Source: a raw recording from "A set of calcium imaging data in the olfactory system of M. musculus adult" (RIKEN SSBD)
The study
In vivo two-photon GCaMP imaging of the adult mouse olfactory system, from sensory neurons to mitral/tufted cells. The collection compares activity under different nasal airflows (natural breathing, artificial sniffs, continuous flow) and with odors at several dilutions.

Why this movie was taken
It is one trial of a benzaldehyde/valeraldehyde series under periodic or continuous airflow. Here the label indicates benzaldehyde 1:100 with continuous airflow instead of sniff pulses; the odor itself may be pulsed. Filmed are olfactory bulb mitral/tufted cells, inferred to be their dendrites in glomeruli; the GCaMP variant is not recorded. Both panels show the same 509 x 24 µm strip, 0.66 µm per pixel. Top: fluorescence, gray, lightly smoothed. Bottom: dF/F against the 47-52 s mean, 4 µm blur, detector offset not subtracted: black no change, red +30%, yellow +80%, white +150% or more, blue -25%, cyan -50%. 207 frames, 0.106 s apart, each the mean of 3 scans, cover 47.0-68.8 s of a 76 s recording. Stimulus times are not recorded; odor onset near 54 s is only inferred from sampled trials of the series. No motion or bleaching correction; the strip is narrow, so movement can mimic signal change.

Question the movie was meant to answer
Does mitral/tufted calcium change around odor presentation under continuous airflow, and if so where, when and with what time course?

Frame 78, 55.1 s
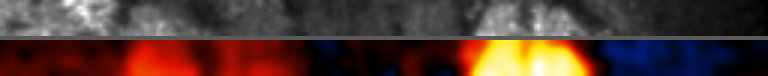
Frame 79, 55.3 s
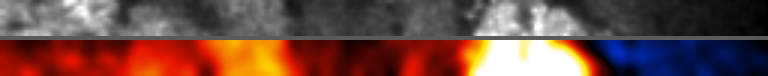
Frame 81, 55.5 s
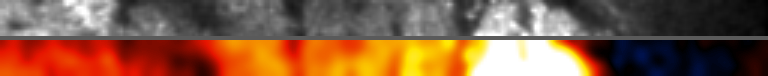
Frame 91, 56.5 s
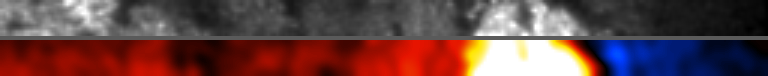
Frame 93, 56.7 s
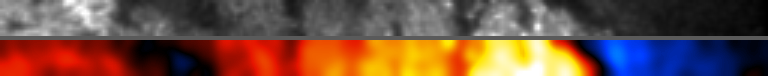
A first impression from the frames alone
Neighbouring glomeruli take turns within each 0.6 s beat, with the lag present from the first beat. Seen: the pair peaks near 55.4 s and the middle tufts near 55.6 s. Middle peaks then coincide with pair lows (56.7, 58.5, 59.2, 61.0 s), and pair peaks with middle lows (56.5, 58.3, 59.0, 59.5 s). From the notes: the mean lag is about 0.27 s, and under valeraldehyde the same glomeruli pulse together. Known: mitral and tufted cells of different glomeruli fire at different sniff phases. Inference: because a similar lag exists on the first beat, the opposition need not be built up by reciprocal inhibition over cycles. It may be a fixed odor-specific latency that happens to be close to half of 0.6 s. A fixed delay and true antagonism predict different results at other pulse rates.

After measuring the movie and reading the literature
Odor sets glomerular timing from the first pulse
When one mouse's nose received benzaldehyde in 0.6-second pulses, a group of glomeruli in the smell centre of the brain lit up about a quarter of a second after its neighbours on the very first pulse and stayed late on all ten, whereas another odor lit both groups almost together.

What cannot be tested comes first: only one pulse period was used, sensory axons were not imaged here, and inhibition was not blocked. Cause is therefore inferred.

Mitral and tufted cells of different glomeruli can respond to one odor sample at different moments. Here benzaldehyde drives a bright pair of glomeruli and a middle group at the same 0.6 s rhythm, almost half a cycle apart. The middle group is late in 20 of 20 beats over two trials; in three valeraldehyde trials of the same field it is within 0.08 s in 30 of 30. The opposition is not made by lateral motion, saturation, scan order or averaging: timing is flat inside each region and steps at its border, and the same processing shows no such lag for the other odor. Focus motion was not measured. 'Taking turns' overstates it, since the pair never falls below about +1.2 dF/F in its troughs.

The reader's main inference survives in part. The lag is 0.23 s on the first beat in both benzaldehyde trials, so opposition does not have to be built over cycles. But it is not a fixed delay. It becomes 0.32-0.34 s at beat 2 and then shortens by about 5 ms per beat. The jump is about one frame, but appears in both trials. I infer an odor- and glomerulus-specific latency as the main cause, with a smaller adjustment by adaptation or inhibition, at about 60%.

Under valeraldehyde the pair pulses as strongly without delaying the middle group, so pair activity alone does not suffice. In the continuous-flow trials, however, the middle group is also driven harder and could override inhibition. Its lack of a clear dip as the pair rises argues weakly against fast feedforward inhibition, which remains a real rival. Decay rates give no consistent sign of truncation, and beat-to-beat sizes are inconsistent.

A weaker region left of the middle group also changes timing. It follows the pair by 0.05-0.14 s at beat 1 and later sits 0.25-0.30 s away in four of four continuous-flow trials; spillover is excluded in the two valeraldehyde ones only.

The benzaldehyde periodic trial (27) does not show this field.

The likely source, Iwata et al. 2017, could not be opened; citing papers say it concerns phase coding of odor identity. Glomerulus- and odor-dependent latency is in print (nearest opened: PMC6397951). This is a new case of a known kind.

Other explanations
1. Fast feedforward inhibition delaying mid within every beat, first included (about 25%). A first-beat lag does not exclude it. Against: no clear mid dip as the pair first rises (-0.06, +0.05, +0.25 at frames 78-80; baseline sd 0.03), and a strong pair does not delay mid under valeraldehyde. The -0.06 is within 2 sd. Glomeruli outside the strip could supply inhibition.

2. Reciprocal inhibition built up over cycles. As sole cause, under 5%: the lag exists at beat 1. As a contributor to the extra 0.1 s at beat 2, about 30% and not excluded; the later shortening (5 ms per beat) is opposite to continued build-up. The extra could also be adaptation, or trough-to-peak shape after the first plateau. (This contribution can coexist with the best explanation.)

3. Mid driven by pulse offset or airflow change, not a late odor response (about 8%). No 0.6 s modulation before or after odor in continuous-flow trials, but valve times are unknown.

4. Motion, scanning, bleed-through or saturation (under 2%; a check and the valeraldehyde trials).

5. Common delivery delay (under 2%): cancels, because the lag is between regions of one frame.

RELATED FINDING: a weaker region left of mid (g3) trails the pair by 0.05-0.06 s (benzaldehyde) or 0.12-0.14 s (valeraldehyde) at beat 1, then oscillates 0.25-0.30 s away in 4 of 4 continuous-flow trials and all three of its subregions. Late amplitude is 0.05-0.16, above the pre-odor maximum of 0.03. In benzaldehyde its late phase equals mid (within 0.04 s) and the dark gap beside mid shows the same phase at 0.05-0.06, so spillover is possible in those 2 trials. In the 2 valeraldehyde trials it opposes mid while the gap follows mid, so spillover cannot explain it.

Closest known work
NEAREST OPENED: PMC6397951 (Homma 2019; passages read): onset latency of juxtaglomerular calcium responses depends on glomerulus and odor, spread over about 150 ms. Same: glomerulus- and odor-specific latency. Differs: local interneurons, respiration-timed stimulation, smaller spread. Left as new here: one mitral/tufted field in which an odor-specific lag near half a cycle is there at beat 1, lengthens at beat 2 and then shortens.

PMC8059884 (glutamate onto mitral/tufted dendrites; passages read): glomerulus- and odor-specific onset latencies, consistent over repeated inhalations and similar to sensory terminals; successive inhalations can facilitate, adapt or suppress. Differs: glutamate signal, no opposition described in the passages read.

PMC6597857 (Short & Wachowiak 2019; passages read): artificial inhalation, diverse mitral/tufted calcium latencies beyond sensory diversity. Differs: 0.25 Hz, mostly single cells.

PMC7378796 (passages read): sniff-locking of sensory and projection neurons, calcium delayed 75-100 ms relative to spikes.

PMC12506969 (passages read): used only for its description of Iwata 2017.

PMC5830510 (inhalation frequency and mitral/tufted responses) and PMC6474342 (selective inhibition among glomeruli) matter most for the proposed tests but are not in the open collection. Iwata 2017 was not opened.

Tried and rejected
- My first reading, that the lag does not change after beat 1, was wrong: one measure used on every beat shows +0.1 s at beat 2 and then shortening.
- Movie 27 first looked like a reversed order of the same glomeruli; registration showed different anatomy.
- Lateral motion, saturation, repeated frames: not the cause.
- Faster decay of mid while the pair is active: at most slight in movie 26, none in movie 25.
- Beat-to-beat peak-size covariance: -0.52 and +0.70, inconsistent.
- Airflow phases in movie 31: the pair lags mid by 0.08 s before odor and 0.00 s during it, so no intrinsic half-cycle offset.
- The third-region test cannot be read in movie 31, where its late amplitude is below the airflow modulation before odor.

